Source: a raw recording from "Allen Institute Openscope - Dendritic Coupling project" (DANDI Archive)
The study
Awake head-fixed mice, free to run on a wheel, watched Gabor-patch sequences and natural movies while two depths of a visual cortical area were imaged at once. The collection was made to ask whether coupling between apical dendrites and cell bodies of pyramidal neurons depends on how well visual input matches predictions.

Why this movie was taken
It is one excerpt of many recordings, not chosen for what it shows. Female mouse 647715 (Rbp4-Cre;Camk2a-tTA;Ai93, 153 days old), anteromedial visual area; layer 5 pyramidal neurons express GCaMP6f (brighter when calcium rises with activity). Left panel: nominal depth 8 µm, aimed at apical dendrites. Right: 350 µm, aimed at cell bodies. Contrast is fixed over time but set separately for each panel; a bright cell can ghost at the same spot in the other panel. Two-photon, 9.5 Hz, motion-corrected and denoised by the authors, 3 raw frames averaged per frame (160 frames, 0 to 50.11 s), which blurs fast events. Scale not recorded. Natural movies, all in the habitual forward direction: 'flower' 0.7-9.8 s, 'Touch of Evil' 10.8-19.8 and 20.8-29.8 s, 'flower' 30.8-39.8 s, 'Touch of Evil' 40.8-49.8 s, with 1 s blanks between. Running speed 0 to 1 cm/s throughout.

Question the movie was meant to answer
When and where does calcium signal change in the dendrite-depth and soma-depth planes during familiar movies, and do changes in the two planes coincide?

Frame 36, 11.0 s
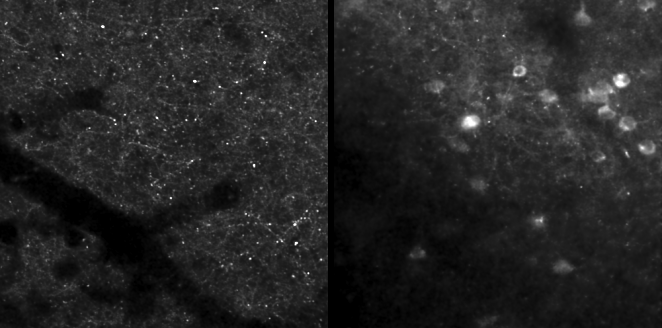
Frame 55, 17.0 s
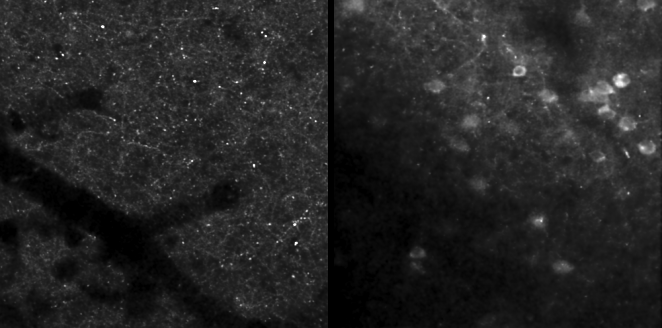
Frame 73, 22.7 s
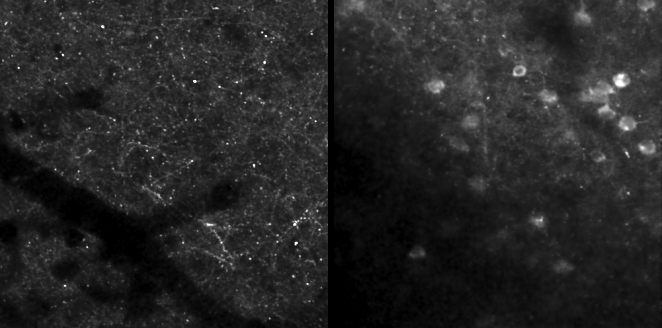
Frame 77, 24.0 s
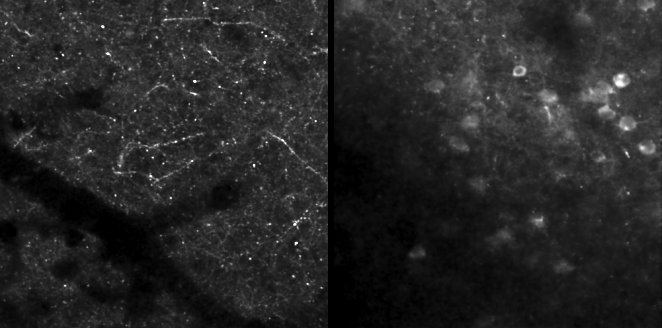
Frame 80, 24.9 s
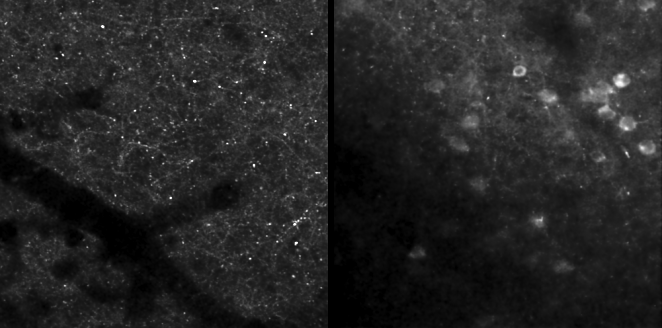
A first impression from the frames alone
The same superficial branches and the same hazy deep patch fire together three times, unrelated to clip time. Seen: one set of superficial branches lights up with a diffuse deep patch at 12.3-12.6, 19.5 and 24.0-24.3 s. The patch follows the same schedule each time, and these times fall about 1.5, 8.7 and 3.2 s into showings of one clip. Known: layer 5 somatic or dendritic spikes can fill trunk and tuft together. Inference: this is one neuron with an out-of-focus soma or trunk point, or a tightly coupled group driven internally. The third event is embedded in a much wider flare, so the unit can fire alone or within a larger event.

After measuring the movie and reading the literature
Surface branches and deep glow flash together thrice
In a resting mouse watching films, one scattered set of nerve-cell branches at the brain surface and one blurred spot deeper down lit up together in 3 of 3 events within 50 seconds, probably because they belong to the same cell, although no connection between them can be seen.

Two tests that would prove a single cell, tracing in a structural stack and event statistics over the full session, could not be run. What is seen is a coincidence in 3 of 3 events, in one branch set and one deep patch of one 50 s excerpt.

Scattered fine processes in the surface plane (a long one near the top, pieces at the left edge, a short stretch in the middle) brighten as a unit at 12.3-12.6, 19.5 and 24.0-24.3 s, and a blurred deep patch brightens with them. The branches were chosen from the first two events; in the held-out third they rose to z 22-26, in all 10 measurable components. With local background removed, patch and branches correlate at 0.91 (best of 151 time shifts 0.35) and neither passes z 4 without the other. Across the deep plane, no place reached more than 5.9 in time-shifted triplets; the patch reached 14.2. A second deep spot at the picture edge also joined all three, more weakly, so the patch is not the sole match.

Motion, clipping and crosstalk do not explain it: branch light in the deep plane is 0.8 units for a 144-unit rise, and nothing shows above the patch, though a real ghost is detected. The soma that burst at 9.8 s contaminates a plain box there, but is quiet in events 2 and 3. Averaging may hide lags below 0.31 s; the short excerpt may hide unpaired events.

The simplest biology is one layer 5 neuron whose tuft crosses the upper plane and whose soma or trunk lies out of focus near the lower one. The patch decays more slowly in 3 of 3 events, as reported for somata. Tightly coupled cells remain possible. The 24 s flare is this unit plus at least one other, since deep patch B and its branches join only then.

Events came at 1.5, 8.7 and 3.2 s into two showings and not in the third: no repeatable lock in three showings, but internal drive is untested.

The unit was found in 0 of 2 other sessions of this mouse. Similar multi-event pairs occur in 3 of 5 other movies, 17 of 31 clusters; 14 lacked a partner and two movies had no testable cluster.

No paper on this dataset was found. The phenomenon is established: Francioni et al. 2019 (PMC6974354) found tuft branches of single layer 5 cells coactive at r=0.92 and 98.6% of dendritic events paired with somatic ones. This is a likely example of known coupling, not a new finding.

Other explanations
(1) Two or more tightly coupled neurons, about 15%. For: the edge spot joins all three events (it may equally be another part of the same cell or a second cell), and deep spots B and C join event 3, C also the tail of event 1, D event 1 only. Against: B, C and D do not follow all three; the patch and branches do.
(2) Interplane crosstalk, below 2%: wrong place and shape; leak 0.8/144 and none at the patch spot, with a real ghost detected by the same test.
(3) Light from the soma that burst at 9.8 s, below 2% for the three events; it does explain the apparent fourth patch rise.
(4) Motion or focus, below 1%.
(5) Processing: averaging 3 frames to 0.31 s can make events up to a bin apart look simultaneous, and the authors' denoising may smooth neighbouring frames; neither would pair the same two places three times with nothing unpaired. The 50 s excerpt can make the pairing look perfect by leaving out unpaired events.
(6) Film drive, not excluded: events at about 1.5, 8.7 and 3.2 s into the first two 'Touch of Evil' showings, 0 in the third, 0 in two 'flower' showings. All three falling in this clip has chance about 0.22 by film time. So no repeatable lock in 3 showings, but 'internally driven' is untested.

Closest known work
Nearest: PMC6974354 (opened, passages; Francioni et al. 2019). Same: tuft branches of one layer 5 cell are coactive (r=0.92), 98.6% of dendritic events pair with somatic ones, coupling is not altered by visual stimulation or running, soma kinetics slower. Differs: sparse, reconstructed V1 cells, gratings and darkness, planes 170 um apart; here dense labelling, AM, films, about 340 um nominal separation and identity inferred. Left as new: only one unproven example in AM during films.
Beaulieu-Laroche et al. 2019: high somato-dendritic correlation, known through PMC6974354 and PMC10860604; not found by search, not opened.
PMC10860604 and PMC10192216 (opened, passages): same project line, separate planes; the latter notes correlated ROIs may be one neuron.
PMC13537764 (opened, passages): merges correlated tuft segments into putative cells. PMC11677229 (abstract only): tuft-wide calcium spikes in barrel cortex.

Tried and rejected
Fourth patch event at 9.8 s: rejected after local subtraction. Crosstalk, motion, clipping: rejected. Event 3 as one wide flare: it repeats the set (615 of 982 event-1 pixels at z>8; 336 of 466 event-2 pixels) plus other branches that go with deep patch B, which is silent in events 1 and 2. 'Patch is the only deep match': rejected, an edge spot also joins. Rematch in rec_15984526 frame 62 (mask z 23): rejected, 8 of 10 listed components silent and deep patch elsewhere. One script failed on formatting. My earlier movie comparison included single-event clusters; replaced by the stricter count in a check.

